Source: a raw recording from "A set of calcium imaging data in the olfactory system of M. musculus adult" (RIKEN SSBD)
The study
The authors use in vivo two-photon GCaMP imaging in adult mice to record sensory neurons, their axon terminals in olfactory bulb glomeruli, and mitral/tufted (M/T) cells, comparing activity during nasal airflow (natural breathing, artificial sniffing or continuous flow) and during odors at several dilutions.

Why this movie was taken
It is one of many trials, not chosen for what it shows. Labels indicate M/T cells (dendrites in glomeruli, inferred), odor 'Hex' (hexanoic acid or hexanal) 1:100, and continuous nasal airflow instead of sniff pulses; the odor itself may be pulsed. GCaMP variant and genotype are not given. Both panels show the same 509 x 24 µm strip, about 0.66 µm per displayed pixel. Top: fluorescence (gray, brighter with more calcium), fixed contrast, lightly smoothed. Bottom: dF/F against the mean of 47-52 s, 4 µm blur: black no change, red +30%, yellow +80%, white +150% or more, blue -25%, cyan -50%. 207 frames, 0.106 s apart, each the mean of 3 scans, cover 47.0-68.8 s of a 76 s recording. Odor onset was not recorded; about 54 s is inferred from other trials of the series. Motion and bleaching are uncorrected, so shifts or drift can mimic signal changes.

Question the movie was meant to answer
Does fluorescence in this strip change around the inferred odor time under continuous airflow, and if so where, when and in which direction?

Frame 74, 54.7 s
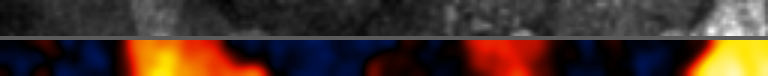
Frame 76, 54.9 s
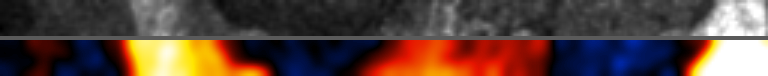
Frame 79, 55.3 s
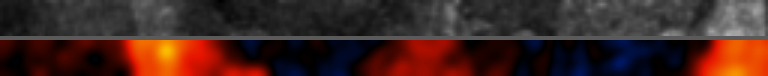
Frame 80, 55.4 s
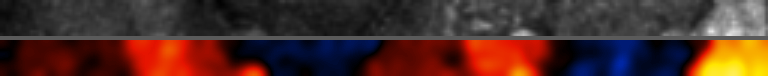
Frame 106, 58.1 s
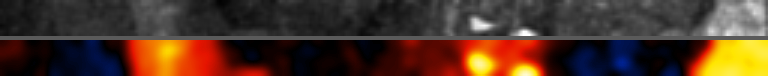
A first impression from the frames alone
The sign of the after-response matches the burst-to-burst trend: the growing glomerulus stays at or above baseline, while the shrinking or non-growing ones go below it. Seen: the middle zone grows from about 30% to 75-80% over the train. After it, this zone stays slightly raised (61.9-62.6 s) and shows small positive events at 64.4, 65.6 and 68.8 s. The streak group collapses during the train, then sits a few percent below baseline in many frames up to 68.8 s. The dim-half core roughly halves, and its footprint is also weakly low in many later frames. The far end does not grow and undershoots by 20-25%. The notes treat the trends and the undershoot separately. Inference: one slow glomerulus-specific variable, such as accumulating inhibition or depletion in some and persistent excitation in others, might set both. There are only four zones, and the dim-half and streak undershoots are near the noise.

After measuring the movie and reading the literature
Growing odor response also dips in some trials
In a strip of mouse olfactory bulb, the one zone whose odor response grows ends up slightly bright several seconds later in 4 of 4 trials while shrinking zones stay slightly dim, but in 2 of 4 trials it first dips too, and tissue that never responded also brightens, so a shared cause is not shown.

The tests that would decide this claim could not be run: no blank trials, no sensory-terminal recordings, and only one growing zone, seen in four trials of one strip. The graded test that could be run came out against it.

Each olfactory-bulb glomerulus receives one receptor type and drives its own mitral and tufted cells. The first reader proposed that zones growing over an odor train stay raised afterwards while the rest fall below baseline, as if one slow variable set both.

The pattern is present in the main movie. Middle neuropil grows from 31 to 79% and stays near +6.7%; streak left and dim-half core shrink (ratios 0.20, 0.42) and sit at -6.2 and -3.8% at 1-3 s; the far end changes little (0.89) and falls to -21%. At 3-8 s the sorting repeats: the growing zone is positive in 4 of 4 trials and non-growing regions negative in 23 of 24 region-trials.

It is not a stable rule. In 2 of 4 trials, both with periodic airflow, the growing neuropil first falls to -10.1 and -7.9%, below its baseline minima, then turns positive. Two slowly decaying cell-body-like structures brighten the zone early (+40 and +33% at 1-3 s in Hex_10), though in Hex_10 neuropil away from them is raised too. Non-responding tissue also rises late in 4 of 4 trials, beyond the growing zone in 2 of 4.

Trend does not grade the after-response: rank correlations over seven regions are 0.32, 0.07, 0.07 and 0.11, and negative in 4 of 4 once the growing zone is left out. Leaving out the far end instead makes them positive in 4 of 4 (0.77, 0.37, 0.37, 0.43), which favors the first reader but depends on that one zone. Onset size does better (-0.71 to -0.96) but was picked afterwards, weakens with fewer regions, and has an exception, a small shrinking patch that does not dip early in 2 of 4 trials.

Processing: averaging three scans smooths single events but cannot set multi-second signs. Colour blur spreads cell-body signal, clipping hides far-end change (9-35% of pixels), and the 47-52 s baseline could shift small values; middle neuropil was already +2.7 and +4.0% before odor in the two continuous trials. The excerpt ends before full far-end recovery. Drift is at most 0.1 pixel after odor in the three movies read.

What is seen is sign and timing; mechanism is untested. I read it as overlapping dip, slow decay and late rise (about 65%). Opposite trends between glomeruli are known (PMC8059884). Late sign sorting in one strip is what remains, as a weak lead. The likely source paper could not be opened.

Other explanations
1. One slow glomerulus-specific variable sets trend and after-sign (first reader), about 8%. For: late sign sorting 4 of 4 trials. Against: early reversal in 2 of 4; no graded relation over seven regions; negative relation without the growing zone in 4 of 4, at 1-8 s.
2. Two classes: growing zones get a late post-odor excitation, others do not; about 20%. For: late positivity 4 of 4, above non-responding tissue in 2 of 4. Against: one growing zone only; non-responding tissue rises as well and further in 2 of 4.
3. Dip scales with onset response, a part of the main reading, chosen after seeing the data. For: Spearman with 1-8 s after-response -0.71, -0.86, -0.96, -0.82. Against: without far end and growing zone -0.2, -0.6, -0.9, -0.5 over five regions; 'bump' is an exception in 2 of 4.
4. Bleaching, drift, focus: about 3%. Against: sharp zone borders, locked to train end, recovery, repeats.
5. Baseline level: middle neuropil is already +2.7 and +4.0% at 52-54.2 s in the two continuous trials, so part of the small late rise may be resting fluctuation.
6. Clipping: 9-35% of far colour pixels in the train. It hides some far-end shrinkage but not the dip.

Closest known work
Nearest: PMC8059884, opened. Glutamate and calcium on mouse mitral/tufted dendrites over successive inhalations facilitate, adapt or are suppressed, by glomerulus and odor. Same: opposite trends side by side; it also describes prolonged increases returning slowly after odor. Differs: suppression is scored only to 0.5 s after odor; no pairing of trend with after-sign in the passages read. Left as new: the late sign sorting in this one strip, with one growing zone.
PMC8474650, opened: mitral/tufted output adapts over odor pulses; no after-sign in passages read.
PMC3578271, opened: juxtaglomerular ON, OFF and inhibited responses; no burst trend.
PMC6597857, opened: inhalation-linked dynamics, rare suppression.
PMC3610170, opened: habituating sniff-linked glomerular responses.
PMC4585128 and PMC5719977, openings only: habituation or adaptation.

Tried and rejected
- Column-wise correlation: rho 0.77 (Hex_10, 1-3 s, no far end) but 0.43 in Hex_9 and 0.04 without far and middle; columns within a zone are not independent.
- Cell-body spill as sole cause of the raised middle zone: rejected for Hex_10 by the rows furthest away (+5.7% colour, +15% gray at 1-2.2 s).
- My first draft's 'not real': withdrawn, since late sign sorting holds in 4 of 4.
- A right-edge slice of the middle zone (columns 536-545) grows (1.89 in gray in Hex_10, 1.38 in Hex_9, 1.30 in Hex_11, 1.42 in colour in Hex_12) and is below zero at 1-2.2 s in 4 of 4 (-1.4, -5.4, -9.2, -8.9%), but it may mix with the neighbouring suppressed patch; not relied on.
- Bleaching and drift: rejected. Noise for early dim-half and streak-L dips: rejected (4 of 4 beyond sham SD).

